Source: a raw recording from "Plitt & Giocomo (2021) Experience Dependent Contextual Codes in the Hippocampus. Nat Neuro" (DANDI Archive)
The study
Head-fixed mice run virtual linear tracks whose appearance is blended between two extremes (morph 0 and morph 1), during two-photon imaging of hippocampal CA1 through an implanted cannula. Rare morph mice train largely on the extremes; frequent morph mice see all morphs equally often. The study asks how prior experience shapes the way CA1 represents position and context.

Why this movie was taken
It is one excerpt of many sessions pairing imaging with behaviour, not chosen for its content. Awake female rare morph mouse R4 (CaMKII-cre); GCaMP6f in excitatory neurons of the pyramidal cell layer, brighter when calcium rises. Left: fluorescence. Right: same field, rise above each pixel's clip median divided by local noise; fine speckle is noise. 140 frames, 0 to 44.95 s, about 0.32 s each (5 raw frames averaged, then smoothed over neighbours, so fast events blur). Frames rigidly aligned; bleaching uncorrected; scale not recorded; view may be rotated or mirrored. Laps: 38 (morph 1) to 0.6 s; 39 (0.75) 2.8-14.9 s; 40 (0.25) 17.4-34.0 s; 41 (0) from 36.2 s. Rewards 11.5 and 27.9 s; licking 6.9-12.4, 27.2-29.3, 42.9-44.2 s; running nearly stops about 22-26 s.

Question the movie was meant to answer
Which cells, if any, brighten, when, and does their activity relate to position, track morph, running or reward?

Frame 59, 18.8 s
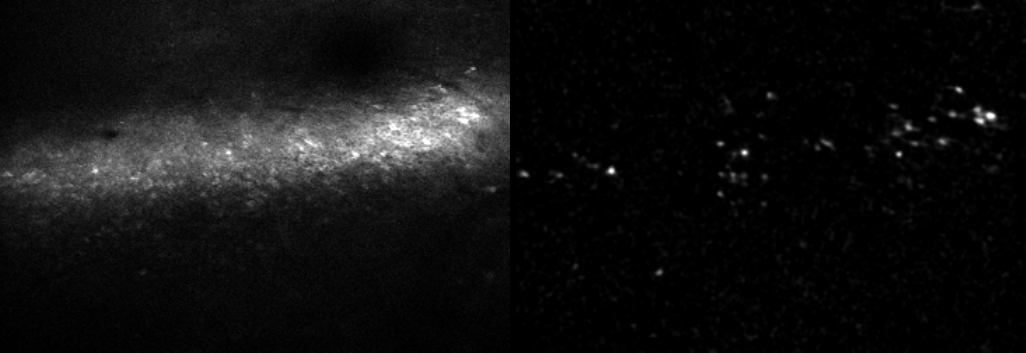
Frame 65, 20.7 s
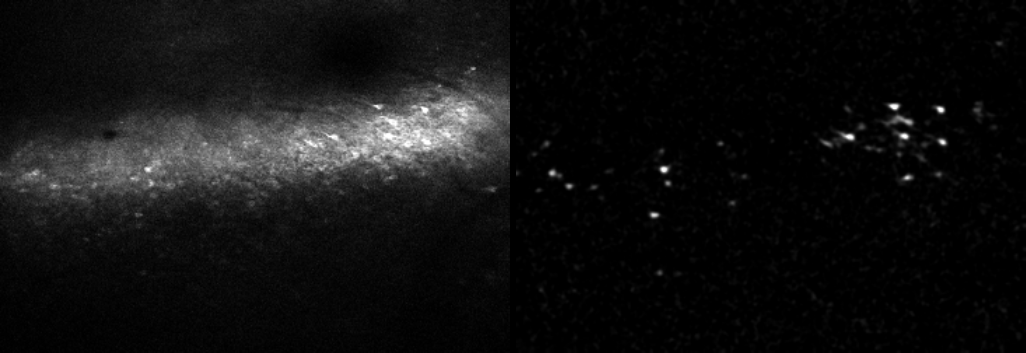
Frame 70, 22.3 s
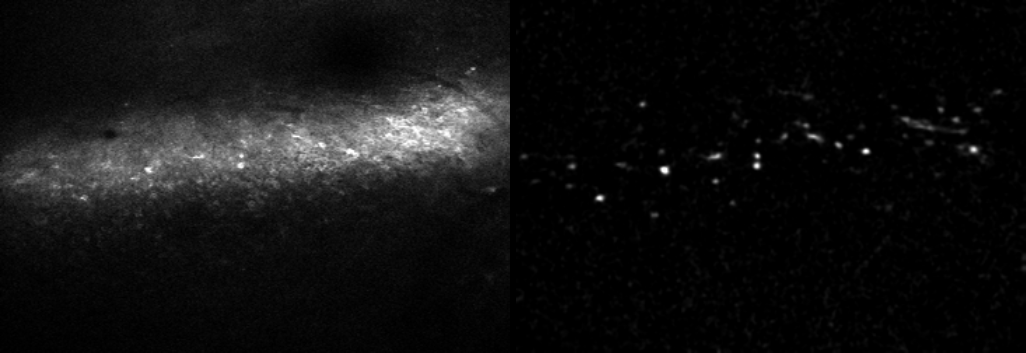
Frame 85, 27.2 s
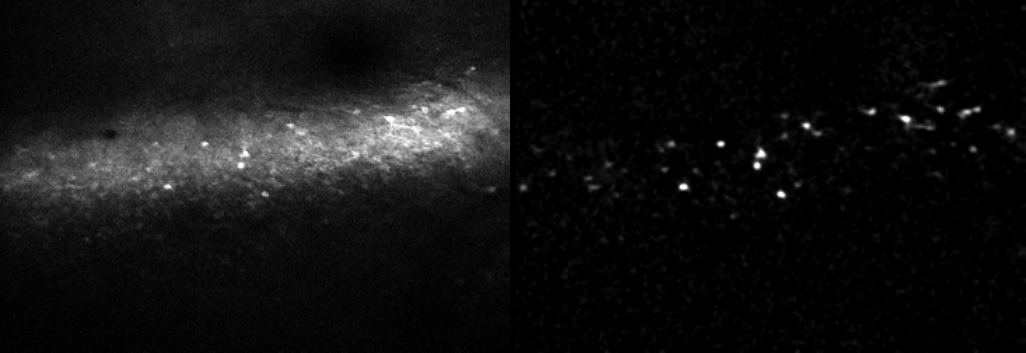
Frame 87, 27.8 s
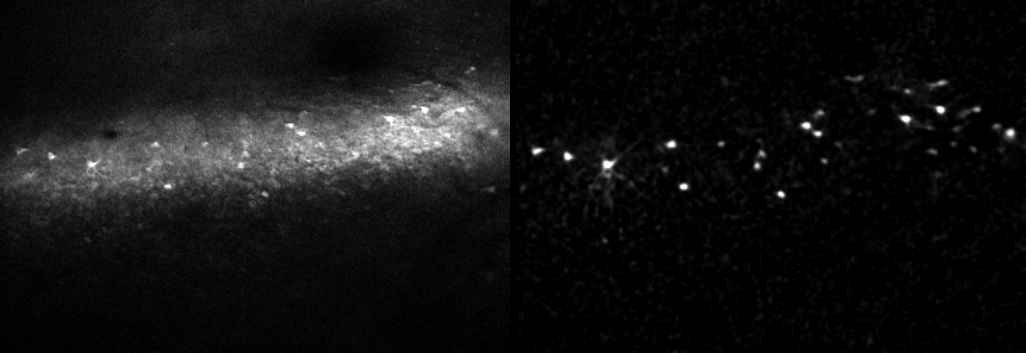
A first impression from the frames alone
One off-band cell fires early in both low-morph laps (0.25 and 0). Seen: a compact signal is present at about 18.8-20.7 s, early in lap 40 (morph 0.25). By eye, a signal at the same site is present at about 37.2-41.7 s, early to mid lap 41 (morph 0). I see nothing there in the shown early frames of lap 39 (morph 0.75). The notes stress that laps 40 and 41 share no more cells than chance, and that the early-lap cells differ. This cell may be an exception, and it is easy to identify because it has no close neighbours. Inference: a few cells may keep a field across the low morphs while most of the population differs, so the maps for 0.25 and 0 may be partly shared. Its position could make it a displaced pyramidal cell with unusually stable or broad tuning. Elapsed time since lap onset is an alternative.

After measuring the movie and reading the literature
Outlying hippocampal cell fires on two similar tracks
One isolated hippocampal cell really does light up near the start of two consecutive laps on two related virtual tracks and not on the lap before, but it also fires elsewhere on those laps, is silent in another session's clip, and is no more overlap than chance would give among 181 active spots.

The tests that would decide this cannot be run here: all laps of the session sorted by morph, and position separated from elapsed time. The tests that can be run go against the interpretation.

The cell itself is real. One of one cell, well below the bright pyramidal band, is active early in two of two low-morph laps (40 and 41) and in neither part of the single 0.75 lap. Its centroid stays within about one pixel, and its raw fluorescence rises by 15 SD in lap 40 and up to 34 SD in lap 41; no random off-band site exceeds 5.4 SD. The spot has an ordinary cell's size, and no other site fires with it in lap 40.

Processing is unlikely to have made it. The signal is in the fluorescence panel as well as the baseline-subtracted one, and rigid alignment moved frames by at most 2.3 px. Averaging and smoothing blur onsets by a few tenths of a second, and the positions are interpolated. The 45 s excerpt matters more: with one lap per morph, falling morph and passing time are the same variable.

The cell is not simply an early-lap cell. It fires again at 28.8 s, just after a reward, and most strongly at about 185 cm in lap 41, where lap 40 is nearly silent. Its whole-lap profiles are essentially uncorrelated (r 0.15 and -0.04).

Nor is it an exception. Two of 181 active sites are early in both laps, against 2.3 expected; over 12 settings the overlap never exceeds chance. In the same clip 0.25 resembles 0.75 more than 0. Across three other mice, one of five 0.25/0 lap pairs shows shared profiles and none shows extra early overlap.

In the one other movie of this field the cell is silent, including a full morph 0 lap, although its lap 40 event would have stood 11.5 SD above noise. Many cells differ between these sessions, so this is weak evidence.

Against my reading: the first surges peak within about 10 cm of each other, lap 39 is clearly silent, and the strictest setting gives 2 overlaps against 0.83 expected (p=0.20). I keep a real low-morph field at about 15% and chance overlap of a broadly firing cell at about 75%.

Cell type, depth and mechanism are inferred or untested. The nearest paper opened, PMC9065029, already describes heterogeneous single-cell changes across morphed environments; what remains is one cell's unusual position. The source paper could not be opened.

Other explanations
1. A real low-morph start-zone field (about 40-150 cm) kept across 0.25 and 0, with a further field on morph 0: about 15%. For: first peaks at about 65 and 60-70 cm, 2 of 2 low-morph laps and 0 of 1 lap at 0.75. Against: 0 of 1 morph 0 lap in the other session (change between sessions or a small focus difference could excuse this), the 28.8 s event, unmatched whole-lap profiles. Needed test, not possible here: all laps of the session sorted by morph.

2. Time since lap or running onset: about 5%. First peaks 1.7 and 1.3-1.6 s after lap start; running speed about 40 and 38 cm/s, so time and position cannot be separated. Against a simple version: no response in lap 39.

3. Rising excitability over the clip, whatever the morph: about 5%. Laps 39, 40, 41 go silent, moderate, strong, and nominal morph falls in the same order, so the two are fully confounded. Not testable in one clip.

4. Artefact (two cells, process of another cell, motion, noise): under 2%. Against: one site within 1 px, 13-28 SD on its own noise, cell-sized spot. For: some other sites correlate with it (0.76, and 0.71 for one in the band), but they share only lap 41 events; none fires with it at 58-66 or 89-91.

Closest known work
Nearest: PMC9065029 (opened at passages). CA1 imaging over a geometric morph series, with heterogeneous single-cell tuning changes and partly correlated maps. Same: cells that carry activity over part of a morph range. Differs: freely moving mice, environment shape, many sessions. Left as new here: only this one cell's outlying position, which has no demonstrated link to its firing.

PMC5321734 (opened at passages): deep CA1 cells often have several landmark-linked fields that persist through context change. Differs: silicon probes, treadmill belt; we cannot tell which side of the band is deep.

PMC8137926 (opened at passages): CA1 fields shift lap to lap and remap across days in virtual tracks. Differs: novelty, not morphing.

PMC3137630 (not opened; abstract): multiple fields per CA1 cell in large environments. Differs: foraging rats.

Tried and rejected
Two cells: rejected.

Process of another cell: correlated sites are 235,156 (0.76), 124,318 (0.71, in the band), 211,87 (0.70) and 163,109 (0.61). All are silent in frames 58-66 (values 1-6 against 83) and 89-91 (0-5 against 36), so they share only lap 41 timing.

The faint 28.8 s hint: real and the same cell. A wide centroid search was first pulled to 266, 132; a restricted search gave 273, 143.

Noise limit: my earlier reading of 3.8 SD as the random-site maximum was wrong, since 3.8 was in raw units; it is 5.4 SD. The bumps at 23.9 and 26.2 s are therefore dropped.

Missing field in rec_15970527: patch registration 0.945 against next best 0.30; faint resting spot at the registered site, no event. But only 45% of main-movie sites had a bright signal at the registered site there, against 35% at displaced sites, so silence across sessions is common and weak evidence.

Population sharing of 0.25 and 0 in this movie: r=0.09, 9 cells, p=0.175. The test has power where expected: R1 repeated morph 0 laps r=0.85, 46 cells, 28 early in both against 4.6 expected. It is weaker in F2's repeated morph 0 laps (r=0.24, p=0.16, 15 cells), so it can miss sharing.

Side result, not claimed: here 0.75 and 0.25 share more (r=0.57, 16 cells) than 0.25 and 0. The 0.75/0 pair is intermediate (r=0.35, p=0.05, 13 cells).

Limits: positions interpolated from 2 s samples; compressed display data; lap 41 incomplete.

